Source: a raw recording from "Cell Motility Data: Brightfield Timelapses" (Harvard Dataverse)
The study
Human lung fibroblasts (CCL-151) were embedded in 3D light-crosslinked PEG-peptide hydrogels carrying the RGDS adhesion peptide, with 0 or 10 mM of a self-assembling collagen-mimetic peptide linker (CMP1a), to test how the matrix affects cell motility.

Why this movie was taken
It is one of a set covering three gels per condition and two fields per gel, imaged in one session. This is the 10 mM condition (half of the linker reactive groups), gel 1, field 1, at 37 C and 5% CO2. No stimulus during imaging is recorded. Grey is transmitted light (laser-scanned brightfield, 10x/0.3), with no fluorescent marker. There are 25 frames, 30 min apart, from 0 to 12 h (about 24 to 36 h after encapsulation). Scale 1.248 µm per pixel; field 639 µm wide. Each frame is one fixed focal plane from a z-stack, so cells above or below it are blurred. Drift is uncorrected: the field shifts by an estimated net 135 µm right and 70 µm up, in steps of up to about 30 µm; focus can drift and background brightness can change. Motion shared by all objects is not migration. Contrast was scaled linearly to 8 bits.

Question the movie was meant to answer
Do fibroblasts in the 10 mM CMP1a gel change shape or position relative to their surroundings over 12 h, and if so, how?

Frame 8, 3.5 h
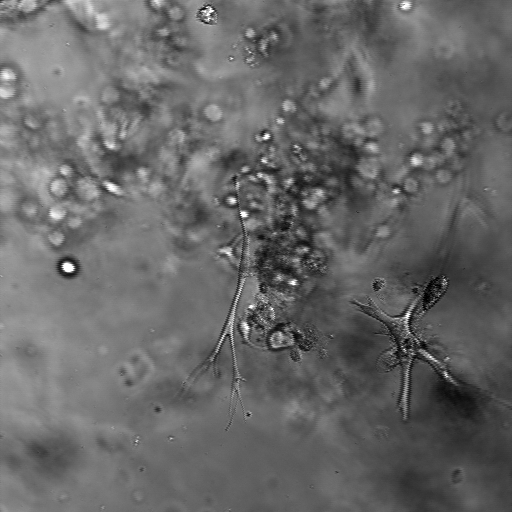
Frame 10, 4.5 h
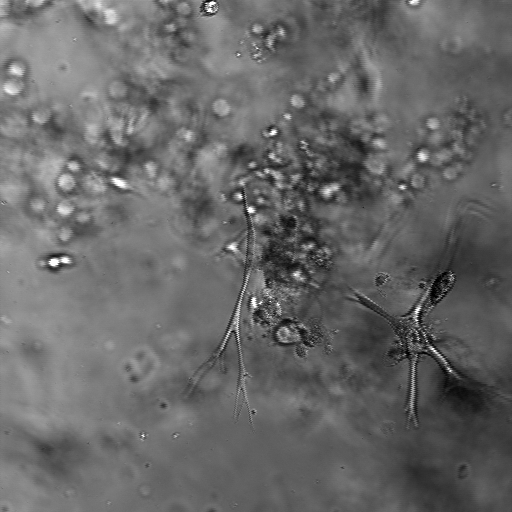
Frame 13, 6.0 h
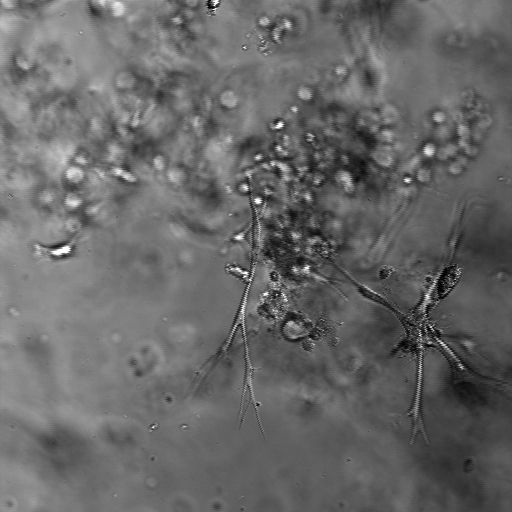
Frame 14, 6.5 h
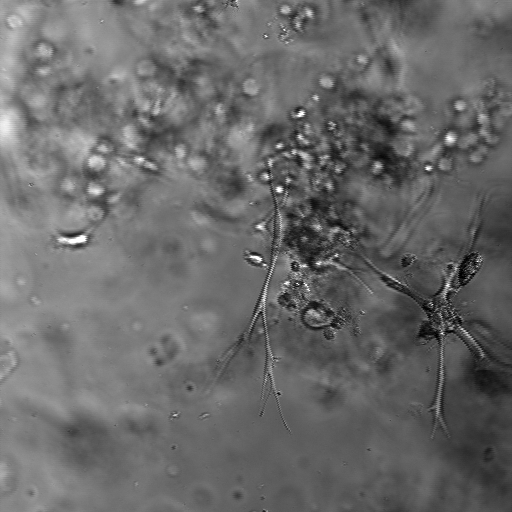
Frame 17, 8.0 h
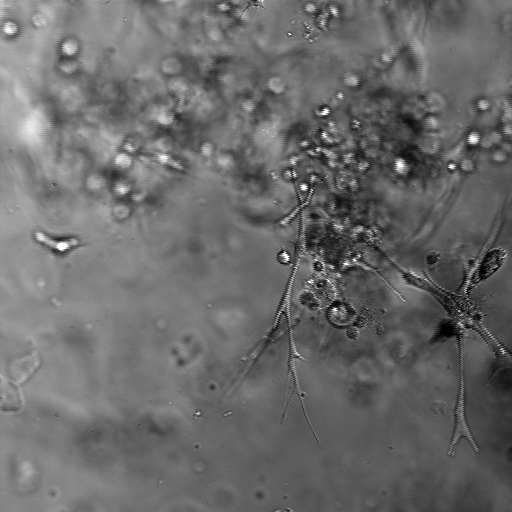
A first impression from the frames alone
The arm grows without a lasting stall and seems to speed up once its forked tip resolves to one prong. Seen: the arm lengthens through most of the movie. From the notes, it gains about 23 µm in 6.5-8.0 h (near 15 µm/h) with two splayed prongs. One prong vanishes between 8.5 and 9.0 h, and the arm then gains about 30 µm by 9.5 h, 28 µm by 11.0 h and 23 µm in the last hour. The forked fibroblast keeps several prongs, and they stall and retract. Inference: two prongs may share a limited supply of membrane, actin or contractile pull, so losing one frees growth for the other. Alternatively, the tip met softer or more open gel. Such steady extension is notable in a crosslinked gel where cleavage might be expected to limit progress.

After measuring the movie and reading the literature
Losing a prong did not clearly speed growth
One fibroblast arm pushed through a synthetic gel at about 17 micrometres per hour for ten hours, forking and dropping prongs on the way, and showed no clear, lasting speed-up when its last fork became a single tip.

The decisive tests (ablating a prong, inhibiting proteases, fast z-stacks) cannot be run on these files, and the one test that could be run, a speed step at prong loss, came out against the finding. What follows rests on one arm measured in detail and three fork losses elsewhere read by eye.

A star-shaped fibroblast sends an arm into open gel. Measured against a static speck beside it, the tip advanced about 170 µm between 2 and 12 h, well described by one line at 17 µm/h. 'No lasting stall' holds, and the reader's distances are roughly right.

The prong loss is real. At 8.5 h the tip has two sharp prongs with a web between them; at 9.0 h one is gone and the other continues as a thick arm. Contrast at the lost site falls to near background while the speck stays sharp. Each frame is a single focal plane, so a steep tilt out of plane could mimic a loss, and could also bias apparent tip speed. Sampling every 30 min hides the loss itself.

The speed-up is not supported. The arm ran at 15.7 µm/h with two prongs and 18.4 afterwards; steps do not differ beyond chance (p 0.32-0.44), though power is low. The step holding the loss is fast (25.6 µm/h), then 9-10 h slows to 10-12, and the quick stretch starts near 10 h. Using whole-field drift instead of the speck would raise the later rate by about 1 µm/h, so a modest rise is not excluded. The reader also treats the fork as one event, but the arm forked or shed side prongs several times in frames 6-11, at the same mean rate.

Forks resolve in 3 of 5 other movies. In 10 mM Gel2_Image1 the survivor goes at about 13 µm/h before and 10-13 after; in 10 mM Gel3_Image2 about 17 before and 12 after. In 0 mM Gel3_Image2 it goes from about 6 to 9-14, which fits release of a shared supply but argues against anything special to CMP1a. So a rise follows in 1 of 3.

The best account is ordinary invasion at a steady mean rate with pruning of weaker prongs. The nearest paper opened, PMC12757058, describes winning and losing arms in branched cells; late commitment is known in neutrophils, and split, retracting protrusions in tumour cells in PEG gels. What is left as new is a null speed record for one fibroblast arm. Membrane or actin supply, tension, gel softness and proteolysis are untested. The source paper could not be read.

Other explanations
1. Shared supply or tension released by prong loss (about 15%). For: average rise of about +3 µm/h, a fast step at the loss, a rise in 1 of 3 events elsewhere (0 mM). Against: p 0.32-0.44; the following hour is slow (10-12 µm/h); 0 of 2 events at 10 mM.
2. Late rise at 10-12 h from softer or more open gel, or from cell contents moving into the distal arm (about 10%). For: best hinge at 10 h; by eye the arm base thins while the distal part is thick. Against: no stiffness or pore measure; the width trace was too noisy.
3. The prong only left the focal plane (about 5%). Against: near-background contrast at its site, speck and surviving tip sharp, a small bump left where it joined. A steep tilt cannot be excluded with one plane.
4. Drift artefact (under 3% for the growth). Reference choice moves rates by about 1 µm/h against growth of 17, but that matters for a 3 µm/h difference.

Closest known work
Nearest: PMC12757058 (opened at keyword passages): branched macrophages and endothelial cells on hexagonal networks; seesaw competition, winning and losing arms, and fewer protrusions favouring long-range migration. Same: competing arms, loss of one. Differs: imposed junctions, other cell types, whole-cell movement. Left as new: only a per-frame tip-speed record for one fibroblast arm in a 3D synthetic gel, with a null result.
PMC10150694 (opened at keyword passages): neutrophil fronts commit late; the loser advances more slowly, then retracts. Same: late divergence. Differs: microchannels, seconds to minutes.
PMC3857815 (opened at keyword passages): dermal fibroblasts and HT-1080 cells in MMP-degradable PEG gels; HT-1080 protrusions split and retract. Same: synthetic 3D gel. Differs: split/retract is described for tumour cells; passages read give no tip speed around it.
PMC4623072 (opened at keyword passages): fibroblasts in 3D collagen with branched protrusions and extension-retraction cycles. Differs: natural gels, no fork test.
PMC4179493 (abstract only): Coronin-1C/RCC2 focus active Rac1 to one protrusion.

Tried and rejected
Consecutive-frame template tracking of the speck slipped in frames 4-12 and was replaced. The threshold connected-component tip finder failed from frame 17 because the arm broke into pieces; those values were not used. One script returned nothing and one failed on a version error. The arm-width trace was too noisy. Single-step speeds at frames 8-12 (up to about 40 µm/h) mix registration error with switches between prongs and are not interpreted. In 10 mM Gel2_Image1 a faint blurred line stays right of the arm after its fork resolves, so defocus is not excluded there; one 0 mM prong also seems to fade by defocus.

